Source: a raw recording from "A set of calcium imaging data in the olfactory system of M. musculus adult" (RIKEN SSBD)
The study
Two-photon GCaMP imaging in living mice of sensory neurons, their axon terminals in olfactory bulb glomeruli, and mitral/tufted cells, comparing activity during nasal airflow and during odors at several dilutions.

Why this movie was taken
It is one recording of many in the odor series, not chosen for what it shows, and may be uneventful. A tracheotomized mouse expresses the calcium sensor GCaMP3 in mitral/tufted cells (dendrites in glomeruli, inferred). Odor: guaiacol 1:1000 (inferred from the file label), exposure 12 s, artificial sniffing at one cycle per 0.6 s (inferred). Stimulus times are not recorded; odor onset is put at about 55 s by inference and is uncertain. Both panels show the same 187 x 32 µm strip, 0.66 µm per pixel. Top: fluorescence in gray, fixed contrast. Bottom: dF/F against the mean of 48-53 s, blurred 4 µm: black no change, red +30%, yellow +80%, white +150% or more, blue -25%, cyan -50%. There are 278 frames, 0.101 s apart, each the mean of 3 scans, covering 48.0-75.9 s of an 81 s recording. No motion or bleaching correction; detector offset not subtracted.

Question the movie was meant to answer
Does mitral/tufted cell calcium change around the odor exposure or with the sniff cycle, and if so when, where in the strip, and in which direction?

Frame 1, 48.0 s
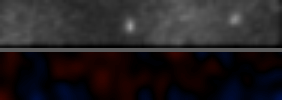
The mitral and tufted cells, the output neurons of the olfactory bulb, appear to be at rest before the estimated odor onset. Each typically sends one primary dendrite into a single glomerulus, where its tuft receives glutamate from sensory axons that all express the same odorant receptor. Depolarization opens NMDA receptors and voltage-gated calcium channels, and GCaMP3 brightens as it binds the incoming calcium. Periglomerular and short-axon cells inhibit both the axon terminals and the tufts, so an odor can excite one glomerulus and leave another silent or suppressed. The tracheotomy separates breathing from nasal airflow, so the artificial sniff sets when guaiacol, or plain air pressure, reaches the sensory neurons.

The diffuse GCaMP3 signal, stronger near one end and in a broad zone past the middle, is probably dendritic neuropil, perhaps of different glomeruli; the borders are too soft to be sure. Two compact bright spots, under about 10 µm across, may be cut dendrites or small cell bodies, but autofluorescence is possible. Neither stands out in dF/F, so their brightness is a steady feature. The weak, patchy rises and falls elsewhere match no structure and look like noise around baseline. One frame cannot show whether calcium follows the 0.6 s sniff.

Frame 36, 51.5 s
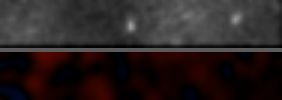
The mitral and tufted cells show no odor-like calcium rise over these 3.5 s, as expected if guaiacol has not yet reached the sensory neurons, but they are not flat. The broad neuropil zone past the middle brightens and dims by about 3% either way every 0.6 s, the inferred sniff period. The near-end and gap tissue follow with only 1-2%. The broad alternating rises and dips, such as the rise at 51.5 s, partly reflect this ripple, with noise on top where tissue is dim.

Plain air pulses probably drive it. Some sensory neurons respond to air pressure, and nasal airflow alone gives rat mitral and tufted cells a respiration-related pattern (PMC3027679), so a little glutamate may arrive with each puff. The ripple is largest in one zone, as receptor-specific airflow sensitivity would predict, and the compact middle spot does not move in step, which argues against displacement. Sniff-linked changes in blood or focus remain possible at this size. Because the interval lies within the reference period, any steady firing is built into the baseline and cannot be seen.

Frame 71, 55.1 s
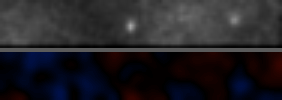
The mitral and tufted cells still show no sustained calcium response as the estimated odor onset arrives; only the small sniff-paced ripple continues, about 2.5% either way in the broad zone and less elsewhere. At 55.1 s guaiacol may not have reached the cilia, and sensory transduction, glutamate release and the rise of GCaMP3 would add further delay.

The shallow dips, across the middle and far neuropil at 53.2 s and near the brighter end at 54.4 and 55.1 s, are only a few percent deep and no larger than the ripple and noise around them. They give no reason to infer periglomerular or short-axon inhibition, which should persist beyond one sniff.

A small structure at the strip's edge, in the broad bright zone, brightens around 54.3-54.6 s and is back at or below baseline by 55.1 s. It was faintly visible before, and a dimmer patch lies beside it, so slight tissue movement is more likely than a dendritic calcium transient. The compact spot near the far end also softens at 55.1 s, probably a small focus shift.

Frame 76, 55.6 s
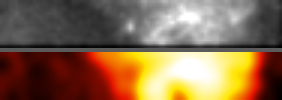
The mitral and tufted cells have begun a strong, localized calcium response, probably because the first guaiacol-laden sniff has reached the sensory neurons. The broad neuropil zone past the middle is at baseline at 55.3 s, gains roughly 20-30% by 55.4 s, and reaches about 150% at its core by 55.6 s. The zone rises nearly together over about 80 µm, glomerulus size, as expected if tufts share receptor-matched axon input; gap junctions between sister dendrites, known from other work, could help synchronize them.

Repeat trials on the same strip begin at times spread over 0.8 s yet at nearly the same phase of the sniff, which fits arrival with an air pulse.

A curved, dendrite-like strand emerges around a less responsive pocket, perhaps a cell body or vessel. The compact middle spot barely changes and stays in place, arguing against movement and for a silent cell or autofluorescence. The dim flank's rise may be partly out-of-focus light over a low baseline. The near-end neuropil gains under 10%. Less than one sniff cycle has passed, so it is too early to say whether the odor response itself follows the sniff.

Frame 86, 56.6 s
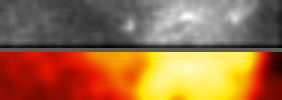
The responding mitral and tufted tufts rise and fall with the sniff while their calcium stays high. Averaged over the zone, GCaMP3 exceeds 140% at 55.8 s, falls to about 120% at 56.0 s, climbs back above 140% at 56.2-56.3 s, and drops to about 110% by 56.6 s. The brightest core partly hides the swing, because the scale ends at 150%. Two troughs 0.6 s apart match the artificial sniff, as expected if each odor-laden air pulse brings a burst of glutamate that ebbs before the next. Such fast falls are within the sensor's reach: at body temperature, purified GCaMP3 releases calcium with a half-time near 0.13 s (PMC4630588). Periglomerular inhibition after each burst could deepen the troughs. Two cycles are few, but a large focus shift is an unlikely cause, because the compact middle spot stays in place.

The near-end neuropil now gains calcium later and more weakly, from about 12% to just over 20%. Because it climbs as the main zone falls, scattered light is an unlikely explanation for this part. A neighbouring glomerulus with lower guaiacol sensitivity is plausible; a second plane shifting into focus remains possible.

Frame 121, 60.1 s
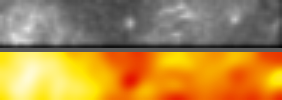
The mitral and tufted cells shift their activity between glomeruli while the first responder keeps pulsing with every sniff. Its peaks fall from above 140% to about 100% by 59.8 s and its troughs from about 105% to 60%, so its average over each cycle declines steadily from roughly 130% to 80%. The near-end tufts climb in sniff-paced steps from about 20% at 56.6 s to 85% by 57.9 s, then plateau near 110% from 58.9 s with only shallow ripples. Their mottled texture emerges while the compact middle spot stays put, so a focus shift is unlikely. Lower-affinity receptors, with input building over successive sniffs, could explain the delay.

In other work, glutamate reaching mitral and tufted dendrites can adapt in one glomerulus and build up over repeated inhalations in another during the same odor (PMC8059884), so both courses may begin in the input. If odor is still flowing, receptor adaptation or GABAergic inhibition is likely in the first zone; inhibition driven by the near-end glomerulus is possible but untested. A small patch at the far edge also rises, mostly after 57.2 s, and settles near 75% without sniff pulses, perhaps a third glomerulus's margin with tonic drive.

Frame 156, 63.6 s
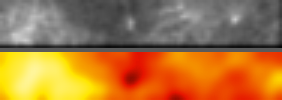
The mitral and tufted cells settle into a sustained response that weakens only in the first glomerulus, probably with guaiacol still flowing. The near-end tufts hold an average of about 110% throughout, with sniff ripples of roughly 10-15% from trough to peak. The first responder pulses on every sniff, from about 95% at its peaks and 55% at its troughs down to about 70% and 40%; its average slips from roughly 75% to 55%. Calcium therefore clears substantially and is topped up again every 0.6 s, so these tufts are still receiving glutamate in bursts.

The two zones do not pulse together: near-end peaks come about 0.16 s before, or 0.44 s after, those of the first zone, which argues against movement or flickering light as a common cause. Their input latencies, or the inhibition that shapes each burst, probably differ.

The first zone's sag fits receptor adaptation, in which calcium-calmodulin desensitizes the cilia's transduction channels, along with GABA-B inhibition of glutamate release. The near-end steadiness shows that a shared fall in odor is not needed. The far-edge patch holds near 75% and hardly pulses.

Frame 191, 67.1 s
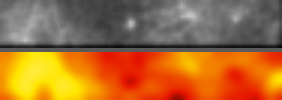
The mitral and tufted cells lose calcium slowly in both glomeruli while the sniff pulses continue. The near-end average falls from about 105% to 90%, and its pulses have grown to about 20% from trough to peak, twice what they were early in its plateau. The first zone still swings by more than 30% on each sniff; its peaks ease from about 70% to 63% and its troughs from 37% to 30%, so it is declining gently rather than level. The far-edge patch drifts from about 70% to the mid-60s.

The deepening near-end pulses suggest that some of its steady drive is fading, so that calcium has more room to fall between bursts; recovery from partial saturation of the sensor would look similar. Because the zones fall by similar fractions, their courses here cannot separate adaptation from a slow loss of odor, and bleaching could contribute a little. Adaptation remains the likeliest cause; other experiments place it in the sensory neurons (PMC4585128) or partly in the bulb itself (PMC8474650). If odor began near 55.3 s, the 12 s exposure is only now ending, so this decline mostly precedes odor removal.

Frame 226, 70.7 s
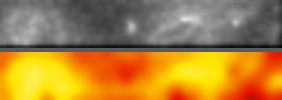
The mitral and tufted cells rebound near the estimated end of the odor, the near-end glomerulus first. At 67.5-67.7 s its tufts skip their usual fall between sniffs, staying near 107% where the previous trough was 80%, and then average about 120% from 67.8 to 69 s before sinking to 85-105% by 70.7 s. The first responder keeps pulsing; its peaks grow from about 65% to 80% and its troughs from 30% to 37% by 70 s, so its average rises from roughly 47% to 60%.

This is probably an off response. In repeat trials on the same strip the near-end jump comes 12.1-12.2 s after each response begins, although those onsets differ by up to 0.8 s, so it follows the end of the 12 s exposure. Some mouse juxtaglomerular neurons are known to fire at odor offset (PMC3578271). Falling odor may let desensitized sensory neurons respond again, or GABAergic inhibition may fade before the excitation does; a pressure change when the odor valve closes could also contribute.

Tissue shifts by less than 2 µm, but only from about 68.5 s, after the near-end jump. Because both zones are elevated together around 69 s, simple suppression of the first glomerulus by the near-end one looks unlikely.

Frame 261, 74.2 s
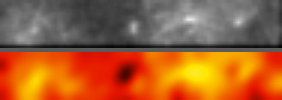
The mitral and tufted tufts of the near-end glomerulus now lose calcium faster than those of the first responder. The near-end average over each sniff falls from about 95% to 53%, with ripples of roughly 15-20%, while the first zone's average slips only from about 59% to 47%. The first zone still pulses strongly, its peaks easing from 80% to about 60% and its troughs from 37% to 29%, so it stands above the near-end zone only at its peaks.

Lingering guaiacol clearing from the mucus could explain this: low-affinity receptors would lose their drive first, while the early, probably more sensitive, glomerulus still receives glutamate with each sniff. Its pulses are several times larger than the clean-air ripple before the odor, so more than airflow is probably driving it. Stronger inhibition of the near-end tufts is an alternative. If odor ended near 67.3 s, calcium this high seven seconds later is too long for GCaMP3 decay alone.

The deepening dip beside the middle compact spot is not inhibition: that spot and the far one have both shifted about 2 µm toward the far end, leaving a deficit behind. This drift may contribute to the new near-end texture, but hardly to the broad fall.

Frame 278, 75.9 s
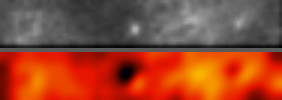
The mitral and tufted cells lose calcium in both glomeruli as the recording closes, while the sniff rhythm persists. The first responder swings from about 60% at 74.2 s to 28% at 74.5 s, back to 59% at 74.8 s, then through further full-size dips at 75.2 and 75.8 s. Pulsed glutamate release with each artificial sniff explains this spacing, which has held since the response began. The near-end tufts dip about 0.15 s ahead of the first zone, as they have since early in their plateau, so a shared movement or flicker does not account for both. The far-edge patch loses calcium smoothly, without visible pulses, so its drive is probably more tonic. In other work, too, glomeruli answering one odor can differ this way, some locked to breathing and others not (PMC8059884).

Successive peaks fall to about 53% in the first glomerulus and 35-40% near-end, consistent with odor clearing from the mucus, though baseline is not reached. The darkest dip beside the middle spot still reflects its displacement, now nearly 3 µm from where it began, not inhibition.

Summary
Mitral and tufted cells collect glutamate from receptor-matched sensory axons in glomeruli, while local interneurons restrain both partners; GCaMP3 reports the resulting calcium entry into what are probably dendritic tufts. From 48.0 to about 55.3 s the tufts showed only a ripple of a few percent at the sniff period. Between 55.3 and 55.6 s, a zone about 80 µm wide past the middle of the strip rose from baseline to about 150% at its core, probably as guaiacol reached the sensory neurons. It then pulsed with every sniff, about 0.6 s apart, to the end of the movie, while its average over each cycle sank from roughly 135% to 80% by 60 s and 47% by 67 s. The near-end neuropil, probably another glomerulus, followed slowly: about 16% at 56.3 s, 85% by 57.9 s, and near 110% from 58.9 s, with shallower pulses. A far-edge patch rose as late and hardly pulsed. At 67.5 s the near-end zone rebounded to about 120% and the first zone's average climbed to 60% by 70 s. Both then declined, to averages of about 38% and 33% at the end, without reaching baseline. Late tissue drift of 2-3 µm affects fine detail but not the main responses.

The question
The movie answers both parts. Calcium rises just after the estimated odor onset: the quiet frame at 48.0 s contrasts with the strong first zone at 55.6 s, and the near-end zone dominates by 60.1 s. Both remain elevated at 70.7 and 75.9 s. The direction is upward; I saw no convincing suppression, since the dark dip by the middle spot at 75.9 s is displacement. Calcium also follows the sniff: the first zone swings by 30-45% between peak and trough on each cycle, the near-end zone by 10-20% and about a quarter cycle earlier, and the far-edge patch hardly at all. Before odor the ripple is only about 3% either way, strongest in the first zone, and probably airflow-driven, though blood or focus changes could contribute. Repeat trials on the same strip show the same pattern. Because odor timing is inferred, exact latency is uncertain.

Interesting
1. The near-end tufts reached their plateau over three seconds after the first zone responded. Lower-affinity receptors or slow release from inhibition could explain this. I am confident of the delay, not the cause. A dilution series would test affinity, since stronger odor should shorten the delay; imaging the sensory axons would show whether the delay is already present in the input.

2. Neighbouring zones differ in sniff coupling: one pulses deeply, one weakly and at another phase, one stays nearly smooth. I am confident of this; whether it begins in the input is open, although glutamate signals onto these dendrites can be either respiration-coupled or tonic (PMC8059884). Glutamate imaging in the same glomeruli, and a change of sniff rate, would test it.

3. The near-end zone rebounded 12.2 s after the response began, and repeat trials show the same interval within about 0.1 s, so an off response is likely. Its cause is open. Varying the exposure length should move it; imaging sensory axons, or local GABA blockade, would separate recovering input from released inhibition.

4. Calcium stayed high, and pulsing, about eight seconds after the estimated odor end, possibly because guaiacol lingers in mucus. Recording odor concentration with a photoionization detector, and stopping airflow at offset, would help distinguish lingering odor from sustained firing.

